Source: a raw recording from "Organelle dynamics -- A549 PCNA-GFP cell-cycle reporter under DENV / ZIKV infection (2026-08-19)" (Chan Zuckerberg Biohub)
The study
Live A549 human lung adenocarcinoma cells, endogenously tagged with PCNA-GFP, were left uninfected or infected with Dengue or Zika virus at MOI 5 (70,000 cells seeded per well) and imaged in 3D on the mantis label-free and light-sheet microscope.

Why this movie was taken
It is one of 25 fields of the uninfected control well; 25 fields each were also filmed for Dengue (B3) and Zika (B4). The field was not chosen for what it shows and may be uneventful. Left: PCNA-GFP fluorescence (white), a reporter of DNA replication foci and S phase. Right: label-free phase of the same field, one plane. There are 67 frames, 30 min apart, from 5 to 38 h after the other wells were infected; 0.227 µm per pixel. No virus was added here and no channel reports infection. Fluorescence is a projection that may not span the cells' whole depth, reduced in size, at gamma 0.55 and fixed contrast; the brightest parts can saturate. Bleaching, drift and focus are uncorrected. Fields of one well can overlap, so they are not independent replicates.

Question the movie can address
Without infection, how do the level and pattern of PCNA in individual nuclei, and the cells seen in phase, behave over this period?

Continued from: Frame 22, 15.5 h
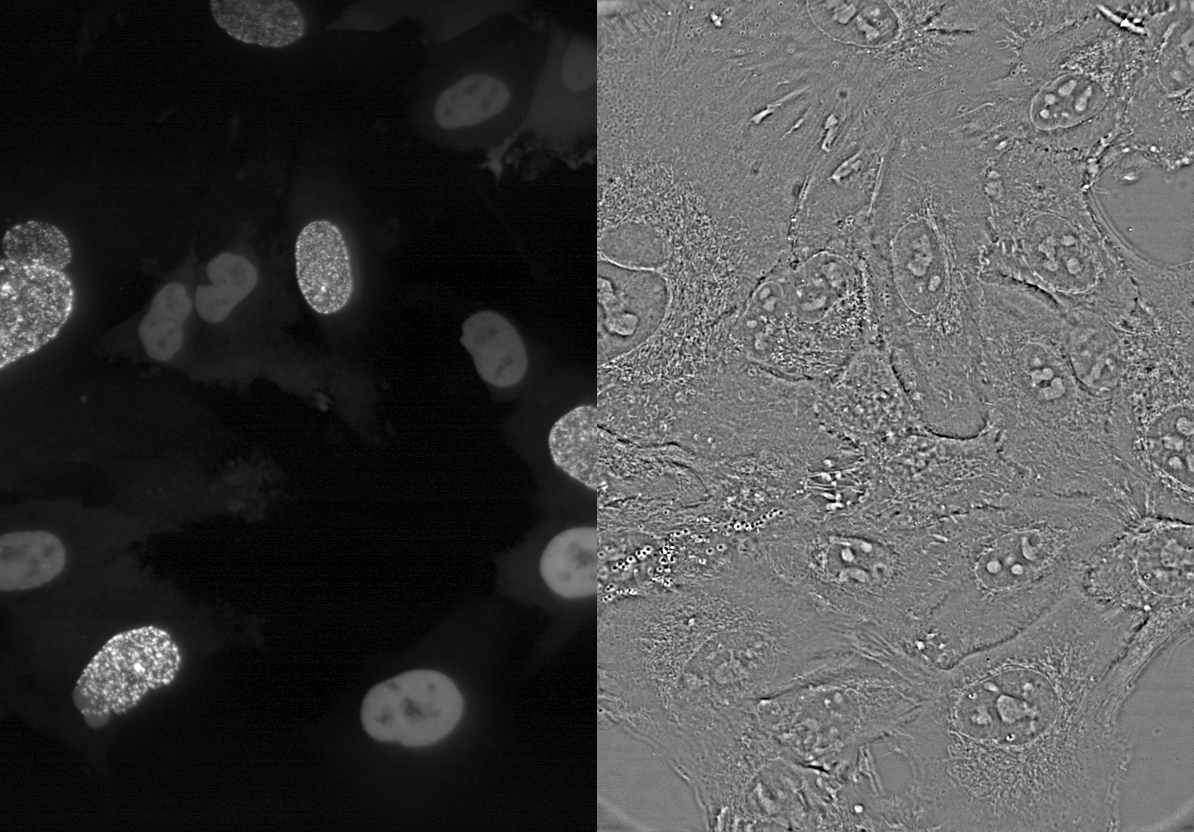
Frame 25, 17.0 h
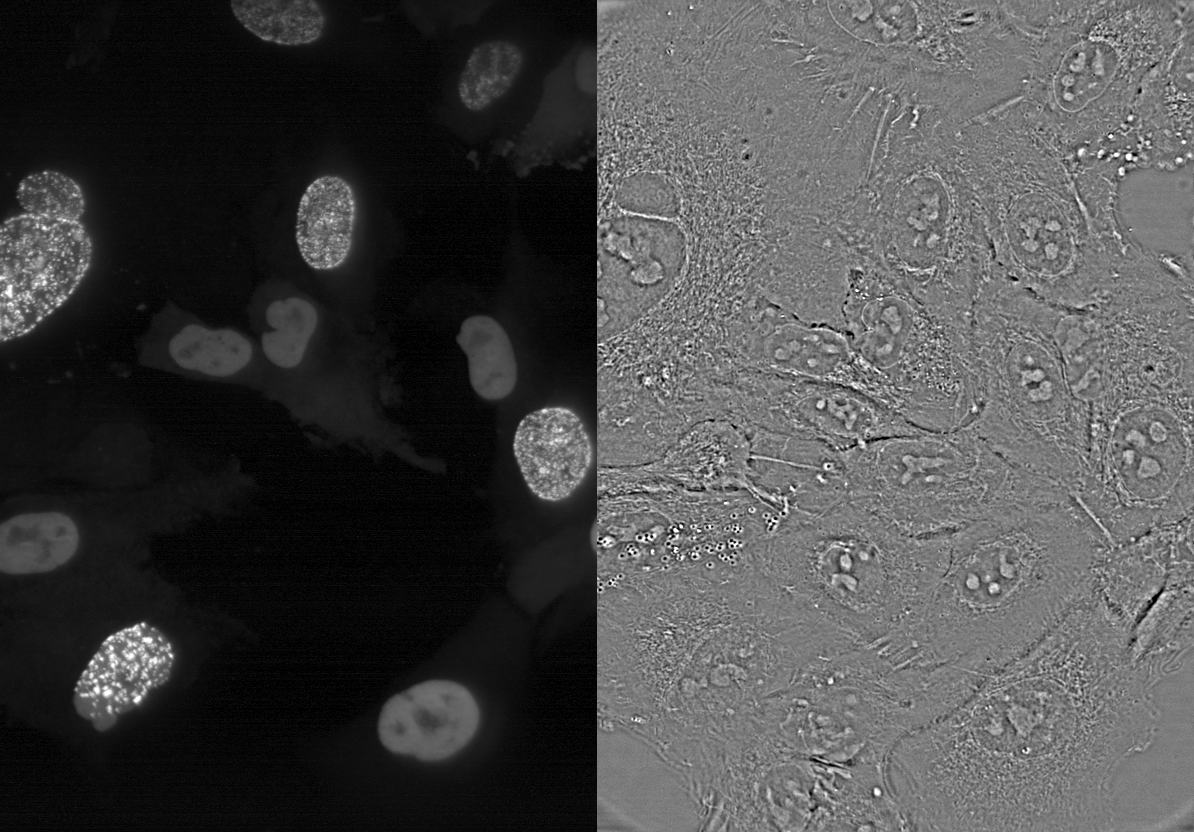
One of the sisters born beside the gap commits to replication. Now in the upper corner, its nucleus stays even through 16.0 h, turns faintly uneven at 16.5 h and carries distinct PCNA foci by 17.0 h, so clamps are probably loading as origins fire. It was born by 11.5 h and has stayed in view, so its G1 lasted about 5.5 h. Its sister, the same age, is still smooth, so a shared birth does not set a shared S entry. The newest daughters also remain free of foci and keep spreading, one sending out a long pointed protrusion.

Where the central cell without detectable PCNA cleaved, two flattened nuclei with nucleoli now lie side by side, completing its division.

The indented lower nucleus gathers PCNA into fewer, brighter clusters, consistent with late S, while the elongated nucleus strengthens its rim and coarsens. The touching pair carries similar foci within shared granular cytoplasm, supporting a binucleate cell replicating in step. One G2 neighbour, the partner that lagged, slides out of view; the earlier finisher remains unrounded.

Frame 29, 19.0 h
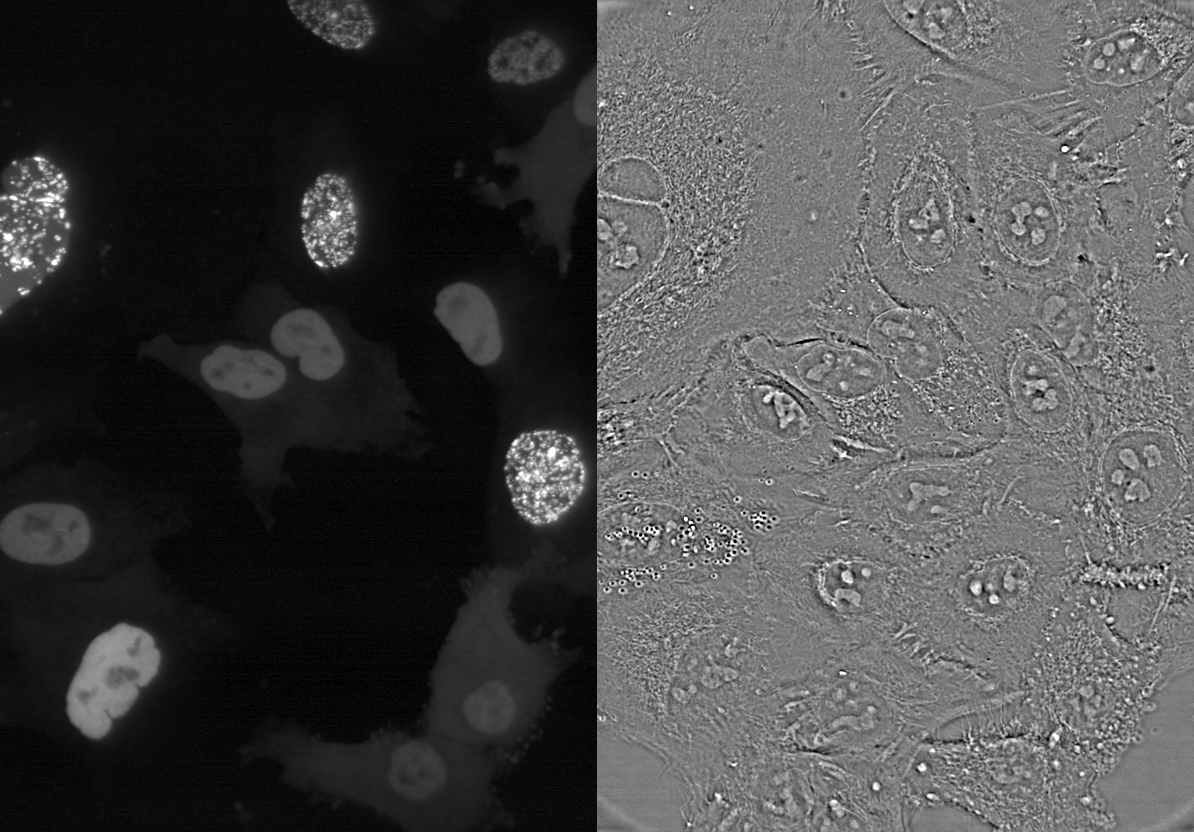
The remaining smooth G2 neighbour finally divides. It is unrounded at 17.0 h, but by 17.5 h the cell is a ball anchored by retraction fibres, with PCNA diffuse throughout it. A dark band where PCNA is excluded matches a plate in phase, probably metaphase chromosomes carrying little loaded clamp. By 18.5 h two blebbing daughters have separated, and by 19.0 h PCNA stands out in two small nuclei, as expected once envelopes re-form and import resumes. This is the earlier finisher, whose foci gave way at 10.0 h, so its G2 lasted about 7 h and a long G2 did not mean arrest.

The indented lower nucleus ends S phase within about an hour: its coarse foci thin at 18.0 h over a rising even pool, leave a few points at 18.5 h and are gone by 19.0 h, consistent with clamp unloading and G2 entry. The other established S phase nuclei, including the binucleate pair, gather PCNA into fewer, brighter clusters, probably approaching late S. The pair born near 12.5 h stays free of foci, so its G1 exceeds 6 h.

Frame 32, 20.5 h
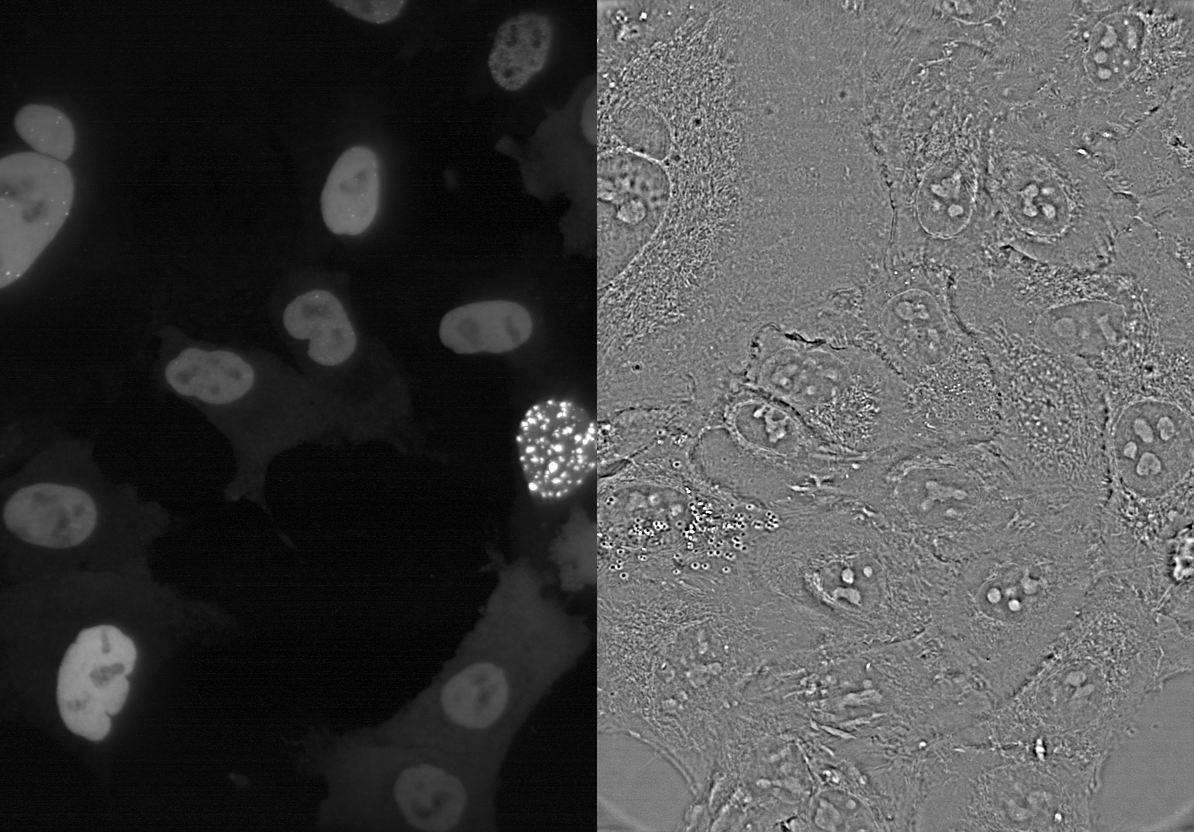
Several nuclei reach the end of S phase together. In the binucleate cell, coarse PCNA foci thin at 19.5 h, become scattered spots over an even pool in both nuclei by 20.0 h, and are nearly gone by 20.5 h. This shared timing strengthens the case for a common cytoplasm synchronising their replication. The oval nucleus above the newer daughters gathers PCNA into fewer clusters until 20.0 h, then turns even with a few points within 30 min, so its last forks probably release their clamps together. It is the once elongated nucleus that entered S at 5.5 h, so its S phase lasted about 15 h. The uppermost nucleus, which entered by 6.5 h, also turns even at the field edge by 20.5 h, after about 14 h. The rounder nucleus to the side still has large, well-separated foci, consistent with late S.

The pair born near 12.5 h acquires faint points by 20.5 h, possibly the first forks after about 8 h of G1, but this needs confirmation. The newest daughters flatten and enlarge their nuclei, with nucleoli emerging. The indented lower nucleus remains smooth and unrounded, consistent with G2.

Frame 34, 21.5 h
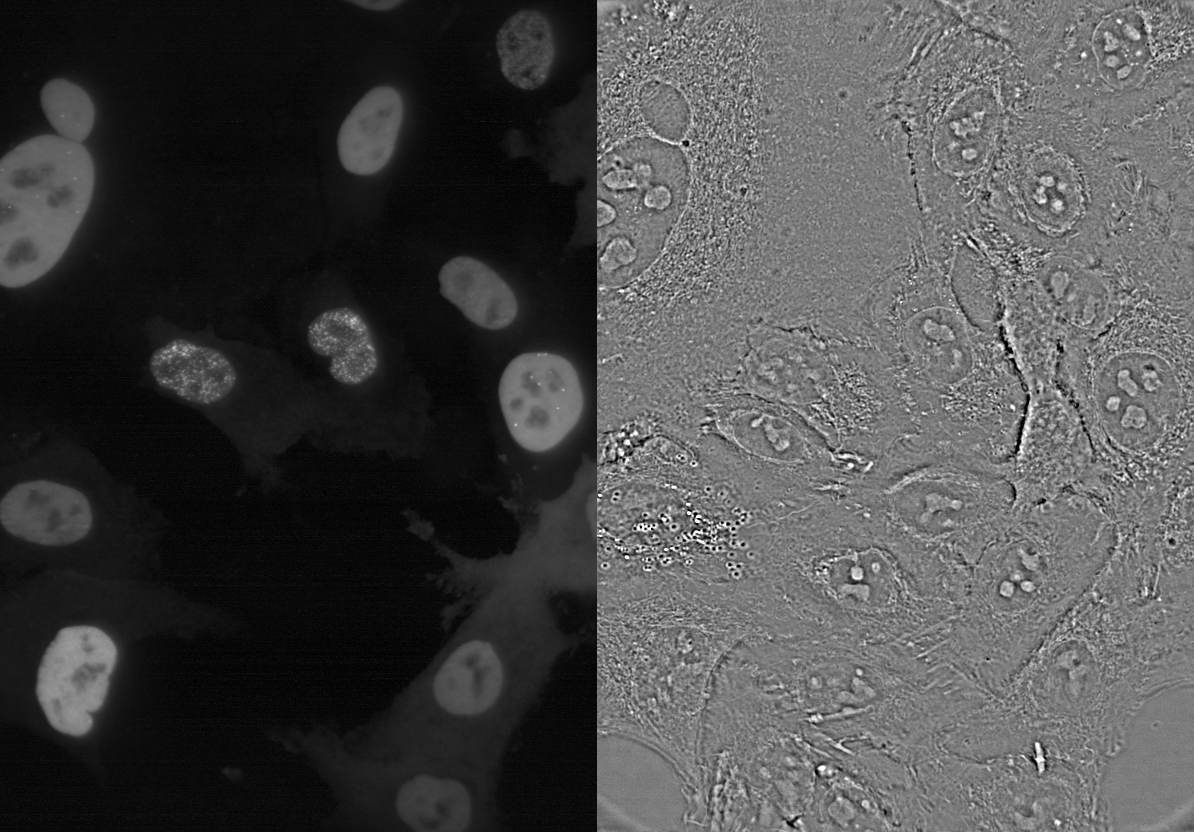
The sister cells born near 12.5 h now start replication almost together. The faint PCNA points of 20.5 h become fine speckles in both nuclei by 21.0 h and bright, dense foci over a depleted even pool by 21.5 h, consistent with clamps loading as many origins fire. Their G1 lasted about 8 to 8.5 h. Shared timing could reflect inherited state, but the sisters born beside the gap have parted: one has replicated since 17.0 h while the other is still smooth at 21.5 h. In other PCNA-tagged human cells most sisters also differed in G1 length [PMC5464964].

The rounder nucleus to the side exits S phase far more abruptly: its large foci at 20.5 h collapse within 30 min into an even pool with a few points, probably through clamp release from the last forks. It had carried foci since 5.0 h, so its S phase lasted at least 15.5 h. The oval nucleus and the binucleate cell lose nearly all their residual points, supporting G2, and the indented lower nucleus is still unrounded.

A neighbouring cell without detectable PCNA contracts into a spindle with retraction fibres at 21.0 h, then narrows at its waist. It may be dividing, but separate daughter nuclei are not yet clear.

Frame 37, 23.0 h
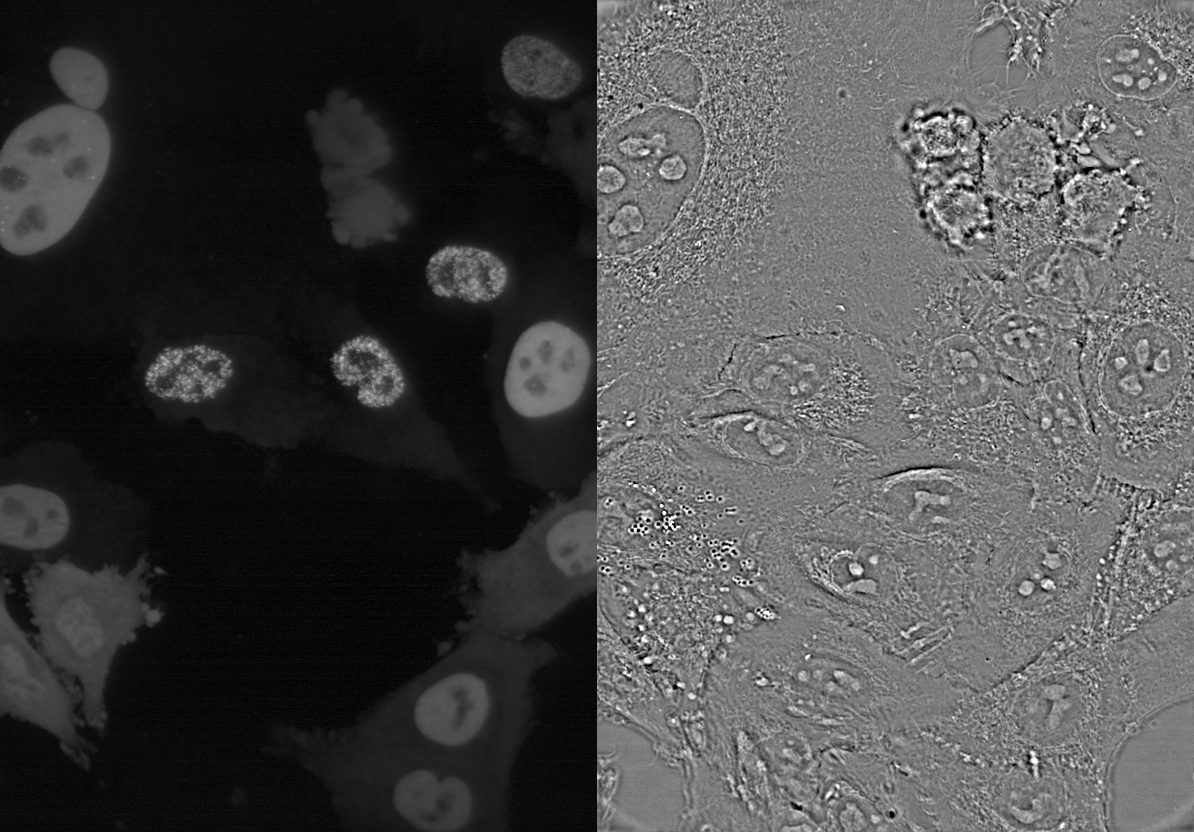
Two G2 cells enter and complete mitosis. The indented lower nucleus releases its PCNA throughout the cell by 22.0 h, consistent with envelope breakdown about 3 h after replication ended. The cell is a cleaving dumbbell at 22.5 h, and by 23.0 h its daughters are already flattening as PCNA begins to collect in their nuclei. The oval-nucleus cell retracts its edges at 22.0 h, rounds with diffuse PCNA at 22.5 h and is two blebbing daughters by 23.0 h, after roughly 2 h of G2. The binucleate cell and the rounder nucleus stay smooth and unrounded.

A smooth nucleus above the replicating sisters fills with PCNA foci between 21.5 and 22.0 h, firing many origins quickly. It is the second daughter of the cell beside the gap, born by 11.5 h, so its G1 lasted about 10 h against about 5.5 h in its sister. The replicating sisters' own foci brighten, probably as more clamps load.

The pinched cell without detectable PCNA did divide: two nuclei with nucleoli now lie at its site. A second such cell rounds at 22.5 h and appears split by 23.0 h.

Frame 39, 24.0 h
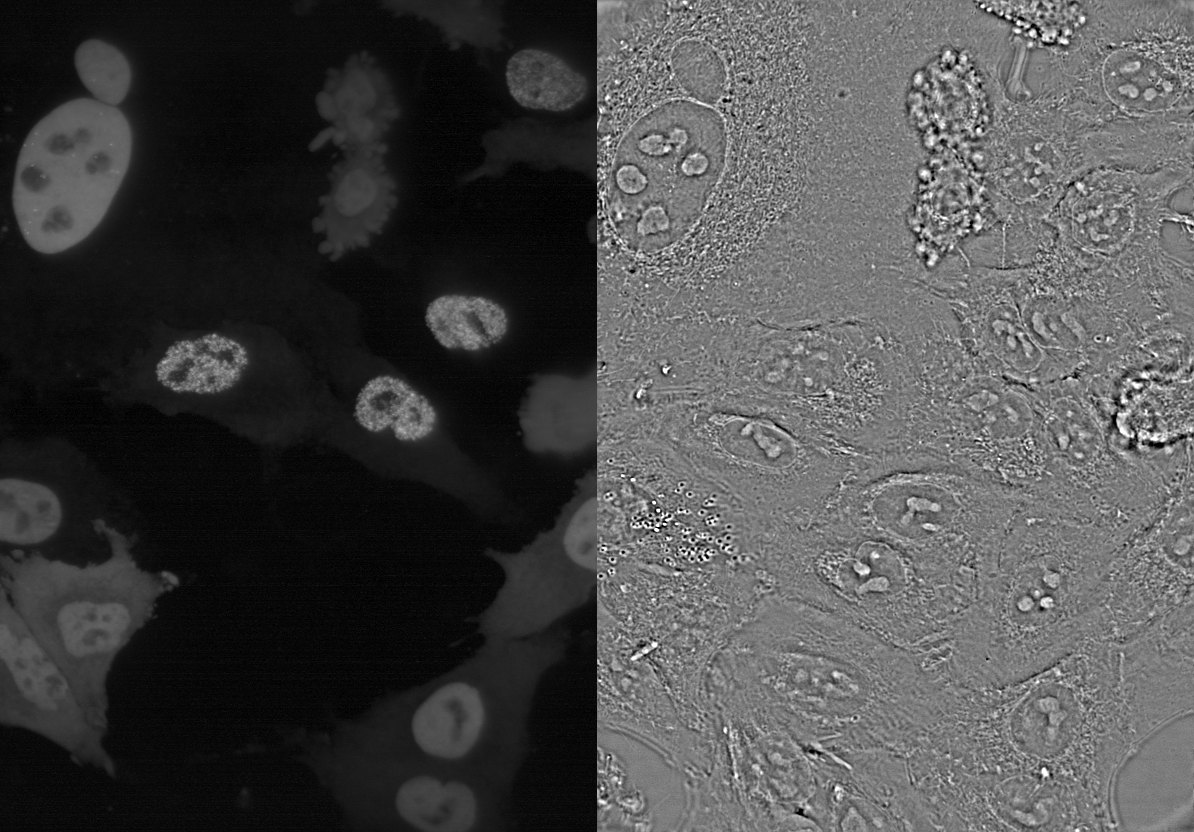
The rounder nucleus to the side now enters mitosis and shows a preceding step. At 23.0 h PCNA is smooth around sharply dark nucleoli. By 23.5 h those dark areas have largely filled in and the nucleoli fade in phase, consistent with nucleolar disassembly in prophase while PCNA is still held in the nucleus. By 24.0 h the cell is rounded with PCNA diffuse throughout, so the envelope has probably broken down after about 2.5 h of G2. The binucleate cell remains unrounded more than 3 h after its foci faded.

The oval-nucleus cell's daughters still bleb but begin concentrating PCNA in small nuclei, while the indented nucleus's daughters are further ahead, with nucleoli excluding PCNA again. The second dividing cell without detectable PCNA has produced two flattened daughters with nucleoli, confirming its division.

The replicating sisters and the nucleus above them carry finer, more closely packed foci, probably because more early-S forks are active.

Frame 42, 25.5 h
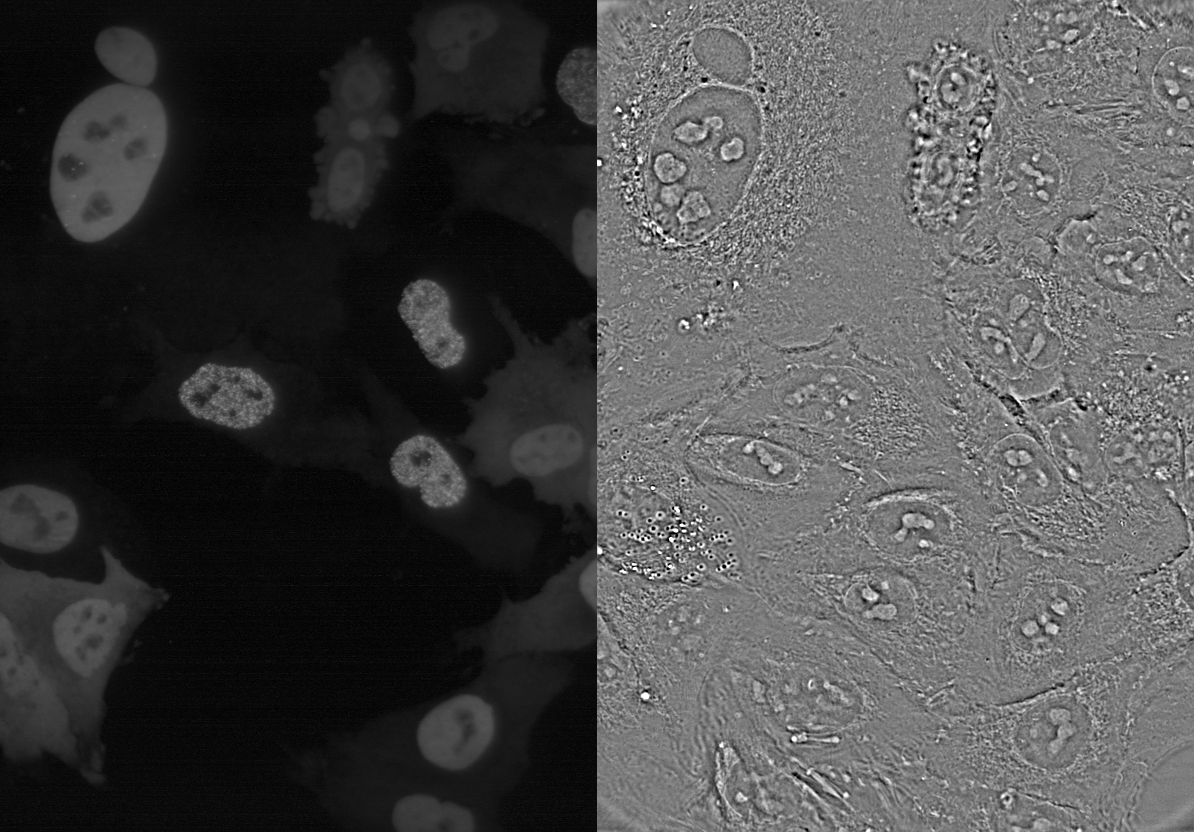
Mitosis gives way to early G1 at very different speeds. The rounded cell at the side has divided by 24.5 h: one daughter is flat with a faint nucleus, and a straight boundary parts it from a second one at the field edge. By 25.0 h PCNA stands clearly above its cytoplasm, consistent with a rebuilt envelope and resumed import. A rounded cell at the upper edge also flattens, with nucleoli excluding PCNA by 25.0 h. The oval-nucleus daughters re-form elongated nuclei and begin to show nucleoli, but still bleb about 2.5 h after division, so nuclear reassembly can run ahead of spreading. At 25.5 h a small PCNA-bright body lies between their nuclei, perhaps a thick bleb or chromatin left out of the main nuclei.

The replicating sisters and their neighbour keep dense, fine foci, slightly more even, consistent with continued early S; the neighbour's nucleus becomes waisted, probably squeezed as its cell moves. The binucleate cell stays smooth except for tiny residual points, unrounded about 5 h after its foci faded.

